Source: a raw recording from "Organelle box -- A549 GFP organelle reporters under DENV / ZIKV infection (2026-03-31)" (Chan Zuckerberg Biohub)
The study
Live A549 human lung adenocarcinoma cells, each well carrying one GFP-tagged organelle marker, were imaged in 3D every 6 h on a spinning-disk confocal. Conditions were two uninfected replicate wells, Dengue virus and Zika virus. The collection pairs organelle reporters with label-free phase volumes over an infection time course.

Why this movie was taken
It is one uninfected control field (well A4) among several, for comparison with Dengue-infected fields of the same marker (well C4). Left panel: GFP-tagged PEX3, a peroxisome marker, as the archive's maximum projection, which may not span the whole cell depth; gamma 0.7, fixed contrast, bright parts can saturate. Right panel: the same field in label-free phase reconstructed from brightfield, one plane. Scale 0.352 µm per pixel. There are only 4 frames, at 0, 6, 12 and 18 h after the first frame, so cells can move, divide or detach unseen between frames. Bleaching, drift and focus are not corrected. No channel reports infection, and no virus was added to this well. Fields of one well may overlap and are not independent replicates. The field was not chosen for any event.

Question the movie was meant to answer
In uninfected cells, do the amount, brightness and distribution of the PEX3 signal, and the number, shape and arrangement of the cells, change or stay the same over 18 h?

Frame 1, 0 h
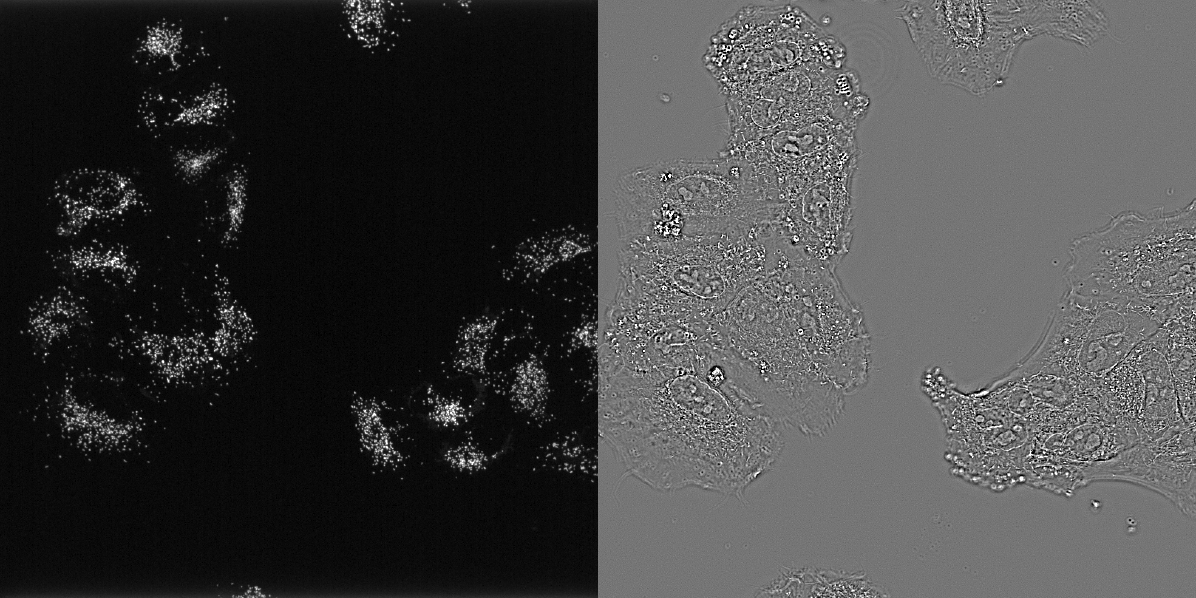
These are A549 lung epithelial cells, growing as cohesive islands on open substrate and making GFP-tagged PEX3. PEX3 sits in the peroxisome membrane, where it docks PEX19 carrying newly made membrane proteins, so each punctum should report one peroxisome or a tight cluster. Peroxisomes oxidise very-long-chain fatty acids, break down hydrogen peroxide and host some of the antiviral adaptor MAVS. Cells maintain them by growth and division, balanced by pexophagy, and place them along microtubules. In other work, Dengue and Zika capsid proteins bind PEX19 and peroxisomes are lost, although the Zika capsid causes loss even when it cannot bind PEX19 (PMC8874546); this virus-free well sets the baseline for judging such a loss.

At the start the cells look healthy: they cover about half the field and are flat and spread, with intact nuclei and nucleoli, thin lamellae at several free island edges, and no obvious rounded mitotic or dying cells. Blebby, granular material on some margins could be vesicles, retraction or debris. Each cell holds many discrete peroxisomes, mostly gathered beside the nucleus and sparse toward the lamellae, probably because microtubule motors and the thicker central cytoplasm concentrate them there. Their density and brightness differ between neighbours: one cell in the upper left island has puncta only about 60% as bright as the typical cell, which may reflect reporter expression or cell height. A few cells in the right-hand island also show faint, diffuse arcs, possibly PEX3 outside peroxisomes or simply autofluorescence.

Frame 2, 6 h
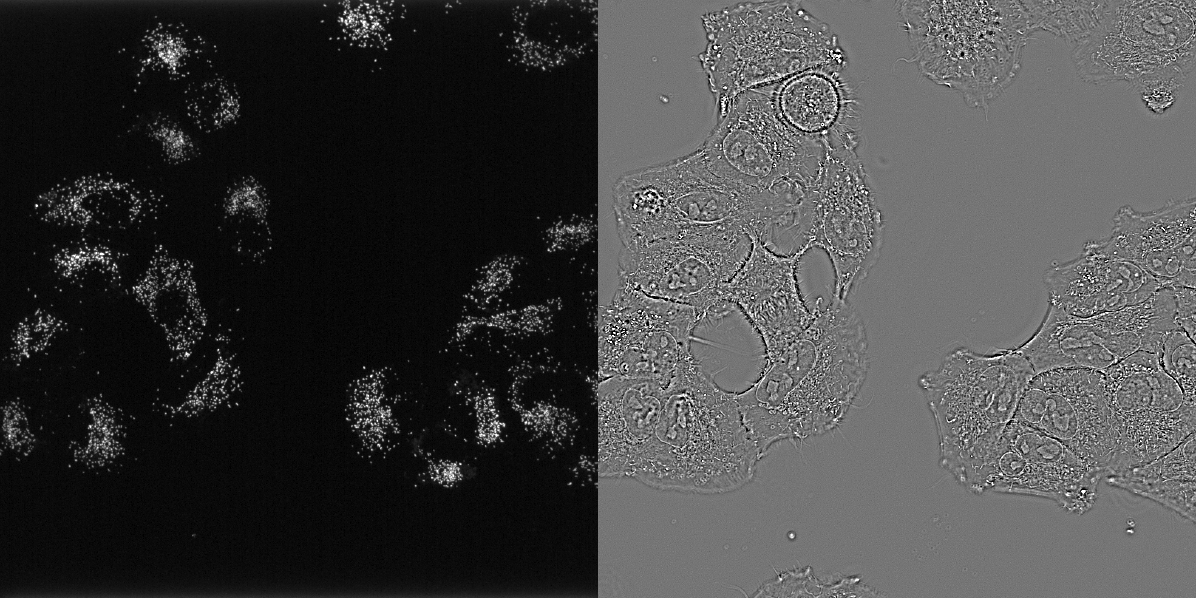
The cells are rearranging within their islands while keeping their peroxisomes, and some are probably entering mitosis. In the left island, cells that formed a continuous sheet have pulled apart, opening two gaps of at least about 330 and 100 µm² on either side of one contracted cell. That cell shows no clear nuclear outline or nucleoli, unlike its neighbours; short rod-like texture fills its centre and its discrete peroxisomes surround this zone. This suggests condensing chromosomes, so the gaps probably opened as the cell retracted on entering mitosis, although general actomyosin tension could do the same. Fine strands across the larger gap look like retraction fibres. The neighbours remain spread with intact nuclei, which argues against a toxic collapse.

Near the top of this island another cell has rounded up, with a smooth outline and fine fibres still tethering it, which suggests mitosis rather than blebbing death. Its peroxisomes are still discrete but about 40% dimmer than in the flat cell that lay there at 0 h, perhaps because part of this taller cell escapes the projection.

A new flat cell has also moved in at the upper right, so the field gains cells by migration. The granular margin of the right island has become a mostly smoother, spread edge, making cell death there less likely. In most flat cells PEX3 puncta keep similar brightness and lie beside nuclei; one elongated cell has its peroxisomes in a band, probably following its shape and microtubules.

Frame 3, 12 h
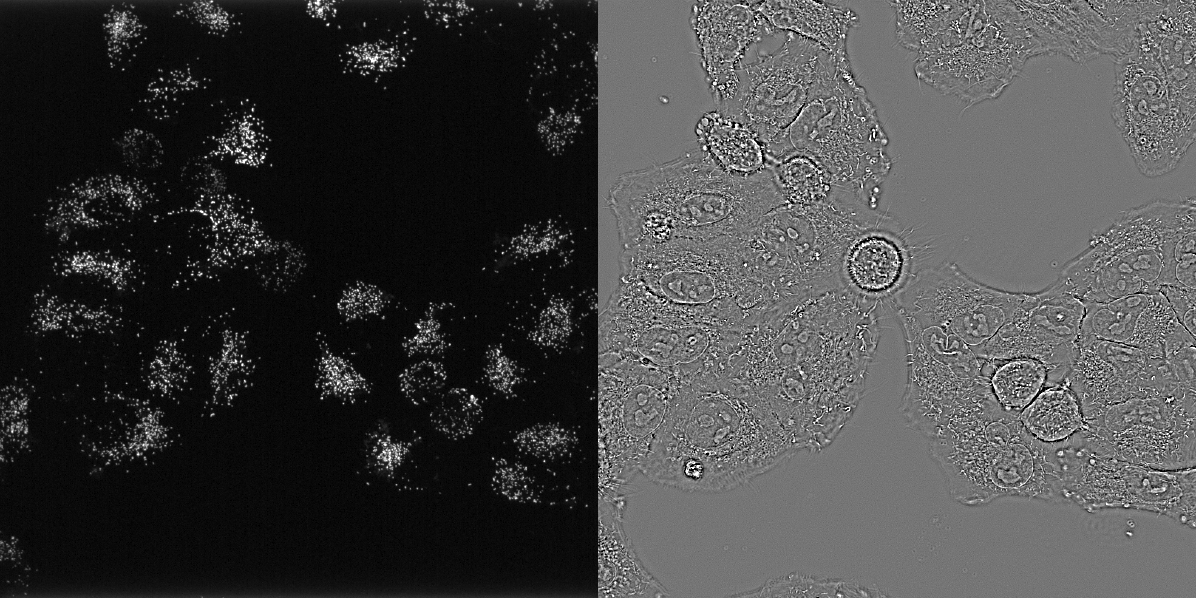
The uninfected cells are proliferating, and their islands are healing and spreading, now over about 65% of the field. In the right island, two rounded cells of similar size lie side by side where flat cells lay at 6 h, most likely new daughters. Each holds many discrete peroxisomes around a darker centre, probably a re-forming nucleus that excludes them, so both seem to have inherited a substantial share. One also has a brighter cluster, perhaps near its centrosome; in dividing HeLa cells peroxisomes gather at the spindle poles (PMC2633614).

A smooth, round cell at the left island's tip, ringed by fine fibres, is probably mitotic. Two rounded cells higher up are joined by a narrow neck, and the one with blebs carries them at the end away from it. This fits late cytokinesis better than death, though no DNA marker settles it. Their puncta are the dimmest in the field, under half the typical brightness. The flat cell nearest this place at 6 h, no longer recognisable, was itself unusually dim, so the pair probably combines a weak reporter inherited from it with cell height beyond the projected depth.

Both gaps in the left island have closed and flat, nucleated cells occupy the place, making the tearing at 6 h reversible; a small new opening lies between cells near the island's top. The earlier round cell is no longer identifiable. Two flat cells lie in its place with bright puncta, consistent with division and with a dimming on rounding that reverses. Flat cells keep abundant, perinuclear peroxisomes.

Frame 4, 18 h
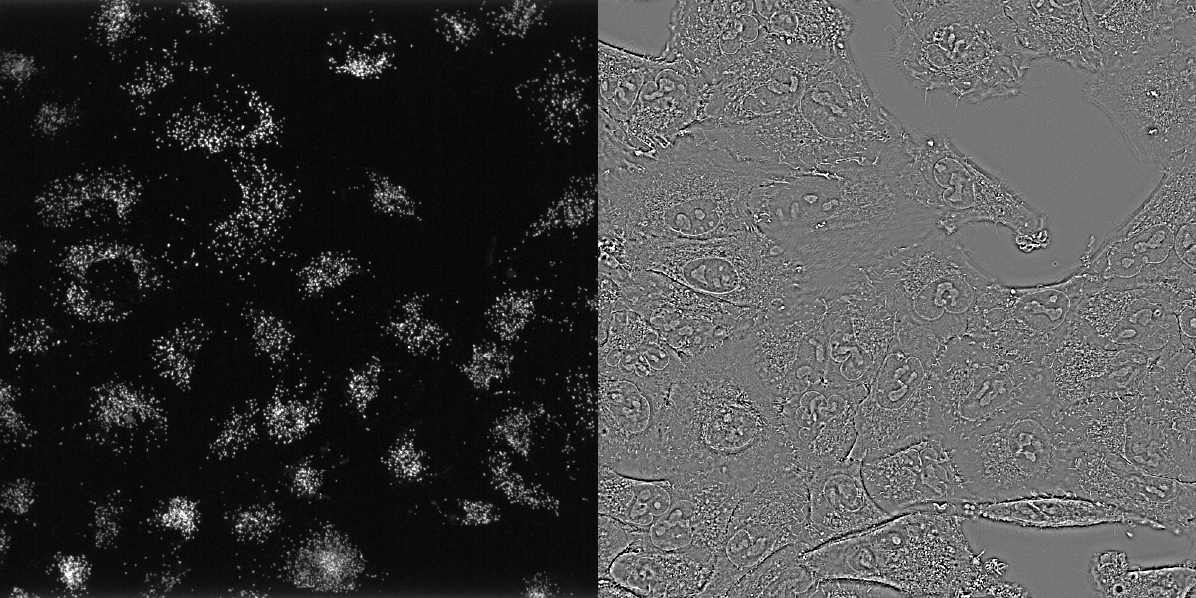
The uninfected cells have closed most of the open substrate, covering almost 90% of the field, and the two islands now form an almost continuous sheet. Cells fill the former channel between them and much of the bare area below, where PEX3 clusters go from one at 12 h to about eight. Division of the few cells nearby could hardly supply so many in six hours, so cells from outside the field probably moved in; division and spreading add to this, and six-hour gaps prevent separating their shares.

None of the rounded cells seen at 12 h remains recognisable. Flat, nucleated cells occupy those areas, which fits mitotic exit and respreading, although detachment cannot be excluded. Two adjacent flat cells at the upper left have the dimmest puncta in the field, about half the typical brightness. They could be the dim, necked pair of 12 h after spreading into the bare space beside it, or newcomers with a weak reporter. One cell at the upper gap has a narrow tail ending in blebby material, probably a retracting rear, and a spindle-shaped cell stretches along the lower gap.

Peroxisomes remain discrete, abundant and mostly perinuclear, with similar brightness in most cells. One cell's ring around the nucleus and the looser arrays in broad cells probably follow cell shape. A few clusters are hazy, possibly from cell thickness. Resolved PEX3 puncta have doubled since 0 h, in step with the clusters, so the baseline is growing cell cover without general peroxisome loss.

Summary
PEX3 sits in the peroxisome membrane and helps import other membrane proteins, so its puncta report single peroxisomes or tight clusters. The cells keep this population by growth, fission and inheritance, balanced by pexophagy, and probably position it along microtubules. At 0 h, A549 cells formed separate flat islands, each cell holding many mostly perinuclear puncta. By 6 h the left island had opened two gaps around a contracted cell without a visible nucleus, probably entering mitosis, and another cell had rounded up; both kept discrete peroxisomes. At 12 h the gaps had closed. A side-by-side rounded pair in the right island looked like new daughters, each with peroxisomes. Three other rounded cells, one probably mitotic and two joined by a narrow neck as in late cytokinesis, had dimmer PEX3. By 18 h none of these remained recognisable, flat nucleated cells occupied their places, and the islands had nearly merged. Division, spreading and immigration probably all contributed. Flat cells kept discrete, abundant peroxisomes throughout.

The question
The movie answers this partly. Cell number and cover clearly rise: between 0 and 18 h PEX3 clusters roughly double (about 20 to 42), and cover goes from about half to almost 90% of the field. Arrangement changes from separate islands with transient gaps (6 h) to a near-continuous sheet (18 h); most cells remain flat, with rounding at 6 and 12 h. Resolved puncta also double and total PEX3 light rises about 1.7-fold, while puncta per cluster, typical punctum brightness (within about 7%), punctate form and perinuclear bias look stable. Rounded cells and a few dim or hazy flat cells are exceptions. Puncta crowded together merge, so these are not true peroxisome counts; saturation, focus and projected depth limit brightness comparisons. Two other uninfected fields, one from another well, also gain cover and puncta at steady punctum brightness. The uninfected fields alone cannot show any Dengue effect.

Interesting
1. Rounding dims PEX3. The 6 h round cell has puncta about 40% dimmer than the flat cell there at 0 h, yet the flat cells in its place at 12 h are bright; a rounded cell in another control field is also dim. Cell height beyond the projected depth is the likeliest cause. The necked pair at 12 h is dimmer still, but the flat cell nearest its place was the dimmest of its field at 0 and 6 h, and two adjacent dim flat cells appear nearby at 18 h, so a weak reporter may be inherited. Confidence in real loss is low. Full-depth stacks with DNA and death markers, sampled every few minutes, would test it, and matter because rounding could mimic infection-related loss.

2. The left island tears by 6 h and heals by 12 h. The opening is certain; retraction of the cell between the gaps on entering mitosis is moderately likely. In another control field, slits open around a similar contracted cell without a visible nucleus, and 6 h later two nucleated flat cells occupy the place. A DNA marker with E-cadherin and myosin reporters, or mild myosin inhibition, would test it.

3. A compact cluster of refractile granules stays beside the nucleus of what seems to be the same left-island cell from 0 to 12 h; a similar cluster lies farther from that nucleus at 18 h, perhaps in another cell. Faint diffuse signal in the PEX3 channel accompanies it in all frames, so it may be autofluorescent or contain GFP delivered by autophagy. It could be autolysosomes, lamellar bodies, lipid droplets or engulfed debris. Persistence to 12 h is fairly sure, identity unknown. LysoTracker, a neutral-lipid dye and electron microscopy would distinguish them.

